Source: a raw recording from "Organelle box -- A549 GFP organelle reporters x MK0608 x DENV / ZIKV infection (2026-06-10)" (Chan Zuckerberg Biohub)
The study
Live A549 human lung adenocarcinoma cells carry one GFP organelle marker and one mCherry virus reporter. Wells are uninfected or infected with dengue or Zika virus, with MK-0608 (blocks viral genome replication) or its solvent DMSO.

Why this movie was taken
It is one field of many in a drug-by-infection collection, not chosen for what it shows. Here, well D3: dengue virus plus 30 µM MK-0608. Top left: GFP-G3BP1 (stress granule marker), a maximum projection that may miss part of the cell depth. Top right: label-free phase, one plane. Bottom left: mCherry pAL40, the dengue infection sensor; from general knowledge, not the record, such sensors are anchored in the endoplasmic reticulum and move into the nucleus when cut by viral protease. Bottom right: merge, GFP green, mCherry magenta. Four frames, at 0, 6, 12 and 18 h after the first; filming began a few hours after virus was added (exact delay and dose not given). 0.352 µm per pixel. Fixed contrast, gamma 0.7; the brightest parts can saturate. No bleaching, drift or focus correction; cells can move, divide or detach unseen between frames.

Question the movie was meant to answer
In dengue-exposed cells given MK-0608, where are the sensor and G3BP1 signals, and does either, or the cells' appearance, change over 18 h?

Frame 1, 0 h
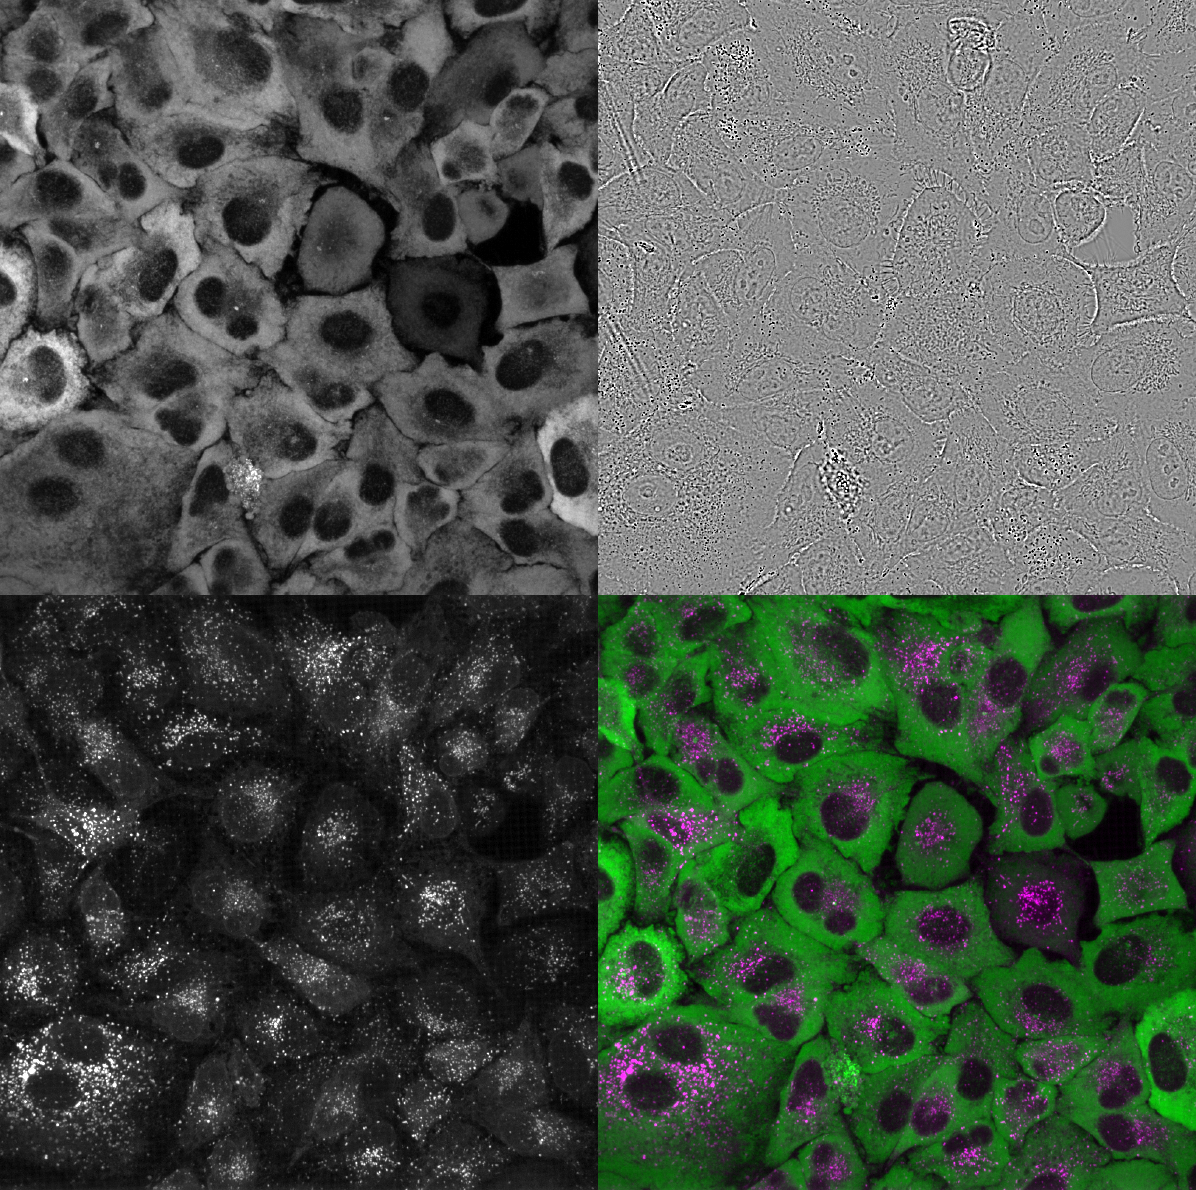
These A549 cells carry two readouts of dengue infection. Dengue's positive-strand RNA is translated at the ER, where the viral protease cuts the polyprotein and the viral polymerase then copies the genome. MK-0608, a nucleoside analogue, should stop that copying but not entry or the first round of translation, so the test is whether incoming genomes alone make enough protease to release the sensor into nuclei. G3BP1 reports a separate response: when stress stalls translation, it condenses with untranslated mRNA into stress granules.

At this point neither response is evident. G3BP1 is spread through the cytoplasm and largely excluded from nuclei, as in unstressed cells; the few small specks are too sparse to call stress granules. Its level differs between neighbours, probably reflecting expression. The sensor is still held outside the nuclei: a faint lacy haze runs through the cytoplasm and traces thin rims around many nuclei, as expected of an uncut protein in the ER and the nuclear envelope. Much brighter puncta cluster beside the nuclei. They are probably lysosomes, where mCherry can outlast other proteins (PMC3931630), though no marker here tests this. Uninfected wells show the same haze, rims and puncta, so this is the reporter's baseline and not a sign of infection.

The cells form a nearly confluent, spread layer, including a very large binucleate cell. One G3BP1-bright granular cluster matches a coarse, blebbed body in phase, probably a dying cell or its remains. The absence of sensor release could mean blocked replication, early infection or uninfected cells.

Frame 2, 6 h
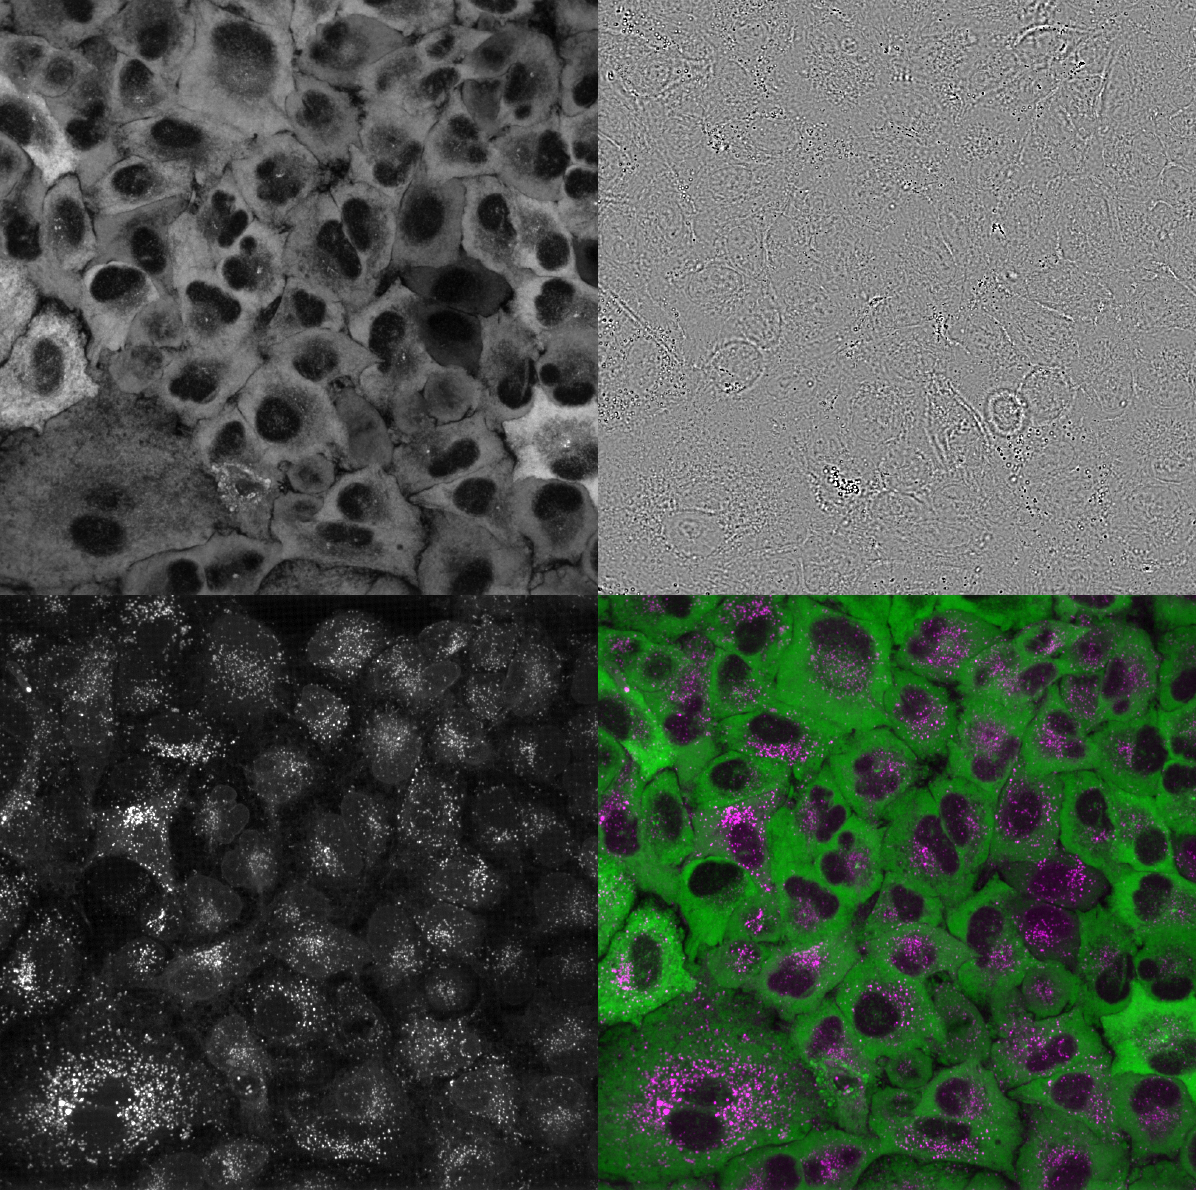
The layer keeps growing without either infection response appearing. Two adjacent cells with unusually low G3BP1 now sit where there was one, probably daughters of a division between frames that both kept its low level. The cell-free gaps beside it have closed, and an oval cell lower down has lost its clear nuclear shadow and carries a faint darker band, possibly a metaphase plate after nuclear envelope breakdown. So translation and the cell cycle seem to be continuing, although the drug's effect on growth rate cannot be judged here.

G3BP1 elsewhere stays diffuse, with only scattered specks. The granular G3BP1 cluster has loosened into a ring, still matching coarse granules in phase, which fits cell remains better than stress granules. The sensor stays in perinuclear puncta and faint ER haze, and nuclei, including those of the persisting binucleate giant, hold no more than the haze seen in uninfected cells. Dengue-infected vehicle wells differ sharply at this same time: roughly 25 to 30 nuclei per field have already filled with sensor. Infection is therefore able to release it by now, and the delay here fits slowed genome copying. With one well per treatment and a denser layer here, a lower virus dose per cell cannot be excluded.

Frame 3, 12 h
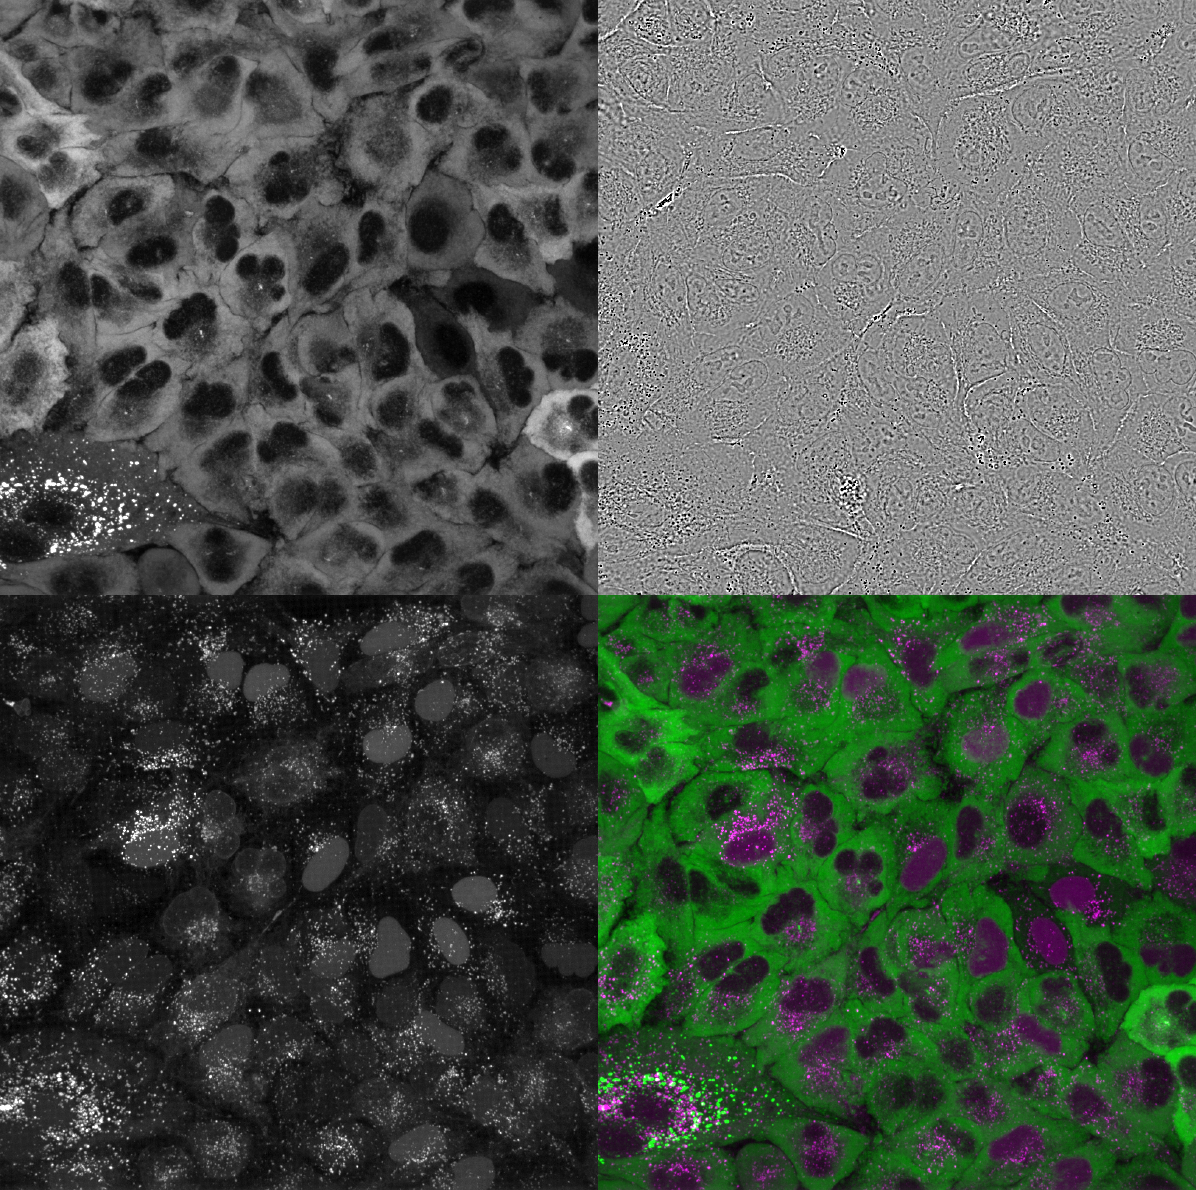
The dengue sensor is now being released. In about 20 cells mCherry fills the nucleus evenly, where at 6 h nuclei held only faint haze, and in the clearest of them the cytoplasmic ER haze has faded, as expected if protease has cut the anchored pool. Both low-G3BP1 cells are positive, which fits an infection inherited by sisters. Other cells keep rims, haze and dim nuclei, and puncta persist. This weakens fully blocked or absent infection: either some replication escapes MK-0608, or protease from incoming genomes slowly accumulates. In vehicle wells most nuclei are already filled, a stage these cells lag by roughly six hours, so the drug probably delays release without preventing it.

Stress granules have formed strikingly only in the binucleate giant. G3BP1 has condensed into many bright bodies around its nuclei, with dimmer cytoplasm between, and the cell has pulled back at its edge. Its nuclei carry at most a weak sensor haze, about half or less of the level in clear positives such as the low-G3BP1 pair, while sensor-positive cells keep G3BP1 diffuse. Here the two responses are uncoupled. In other work dengue-infected cells lack stress granules and resist arsenite-induced ones (PMC6613768), yet a few sensor-positive cells in the vehicle wells do have granules by now. The giant's trigger, viral RNA or unrelated stress, is unknown.

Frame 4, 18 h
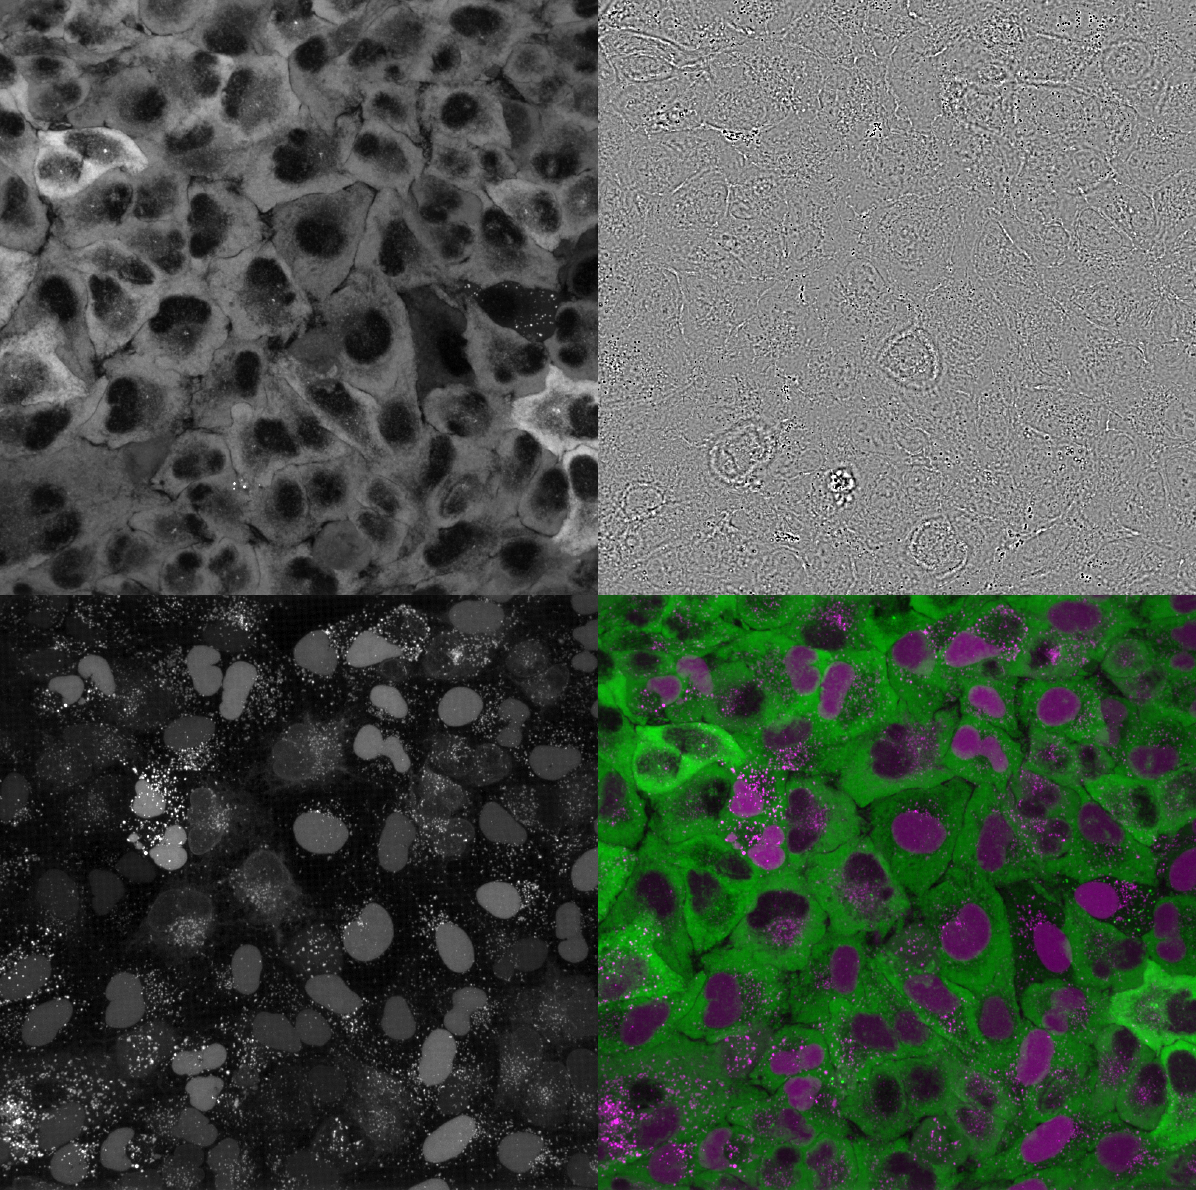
Protease release of the dengue sensor is spreading and deepening. mCherry now fills about 50 nuclei against about 20 at 12 h, and several earlier positives, including both low-G3BP1 sisters, are brighter, the sisters by about 1.5-fold. Around filled nuclei the ER haze and nuclear rims have gone, leaving only puncta, while the remaining negative cells still show both; the anchored pool has probably been cut almost completely in infected cells. The punctum-rich positive cell seems to have divided into two positive neighbours, but division alone cannot explain so many new positives. Delayed but eventually widespread release fits replication that MK-0608 slows but does not stop; translation of unreplicated genomes could contribute, since cleaved mCherry accumulates. Late-starting infections or new virus could recruit cells; the frames cannot separate these.

The giant's granules are gone and G3BP1 is diffuse in its place, suggesting that translation has restarted if this is the same cell. That identity is uncertain: of two adjacent nuclei there, one holds sensor and the other is dark, so neighbouring cells may overlap it. One low-G3BP1 sister now has small G3BP1 granules, with dimmer cytoplasm between them, beside a sensor-positive nucleus, so the two responses are not exclusive. Most positive cells still lack granules, although in one vehicle field many positive cells have them by now.

The layer remains intact. Three rounded cells with uniform G3BP1 and no nuclear shadow are probably in mitosis, so infection has not visibly caused widespread death.

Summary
Dengue RNA is translated at the ER, where viral protease can cut an ER-anchored reporter and free its mCherry to enter nuclei. MK-0608 should block genome copying but not initial translation. G3BP1 separately reports stalled translation by condensing into stress granules.

At 0 and 6 h, the sensor lies in a faint ER haze with nuclear rims and in bright perinuclear puncta, probably lysosomal, just as in uninfected wells, while G3BP1 is diffuse. By 12 h, sensor fills about 20 nuclei and by 18 h about 50. Positive cells lose the ER haze, and several early positives, including two low-G3BP1 cells that are probably sisters, brighten. Protease activity is therefore growing despite the drug, but roughly six hours behind vehicle wells.

Stress granules are rare. A binucleate giant cell has many at 12 h and none remain in its place at 18 h, when one low-G3BP1 sister has small granules. Most sensor-positive cells keep G3BP1 diffuse. The layer stays nearly confluent, with probable mitoses, so growth and infection continue together.

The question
The movie answers the descriptive question clearly for the sensor and partly for G3BP1. Sensor is in cytoplasmic puncta and ER haze at 0 and 6 h, enters some nuclei at 12 h and many at 18 h. G3BP1 stays cytoplasmic and mostly diffuse, with granules in the giant at 12 h and in one sister at 18 h; six-hour gaps could hide shorter episodes. The cells' appearance shows no widespread death.

Whether MK-0608 works is answered only in part. Two vehicle fields already have about 25 to 30 filled nuclei at 6 h and are mostly filled at 12 h, while this field and another from its well start later; uninfected fields with or without drug show no comparable filling. This suggests that the drug delays infection without stopping it. Dengue cleaved a similar ER-anchored reporter from about 8 h after infection (PMC9640912). But this is one well per treatment, and the vehicle fields are sparser, so dose per cell may differ. Slow protease accumulation from incoming genomes also remains possible. Replicate wells with viral RNA measured are needed.

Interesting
1. The giant's granules formed between six-hourly frames, with at most weak nuclear sensor, and were gone six hours later. Two uninfected fields show no such granules, while one vehicle field has many granule-bearing, sensor-positive cells at 18 h, so an infection-linked response is plausible; yet another field of this well has one granule-bearing cell at 0 h. Dissolution is likely, but the cell's identity at 18 h is uncertain and the cause is unknown. Faster imaging with double-stranded RNA, phospho-eIF2α and translation labelling would test it.

2. Many nuclei look lobed from 6 h, but lobing does not mark resistance to infection. Lobed nuclei also occur in uninfected wells with and without drug, and many sensor-filled nuclei in vehicle wells are strongly lobed. Crowding, abnormal division or imaging stress could explain it. I am fairly sure that neither drug nor virus is required; a DNA stain and blinded scoring would test whether either adds to it.

3. Sensor puncta look sparser by 18 h as nuclei brighten. Bright puncta also decline in uninfected wells, to roughly half to two thirds of their starting area, so bleaching, focus or turnover explains part of it. The loss of ER haze is the firmer sign: it fades in infected cells but not in uninfected ones. A lysosome marker and a cleavage-resistant sensor would separate diversion of new sensor from degradation of old.

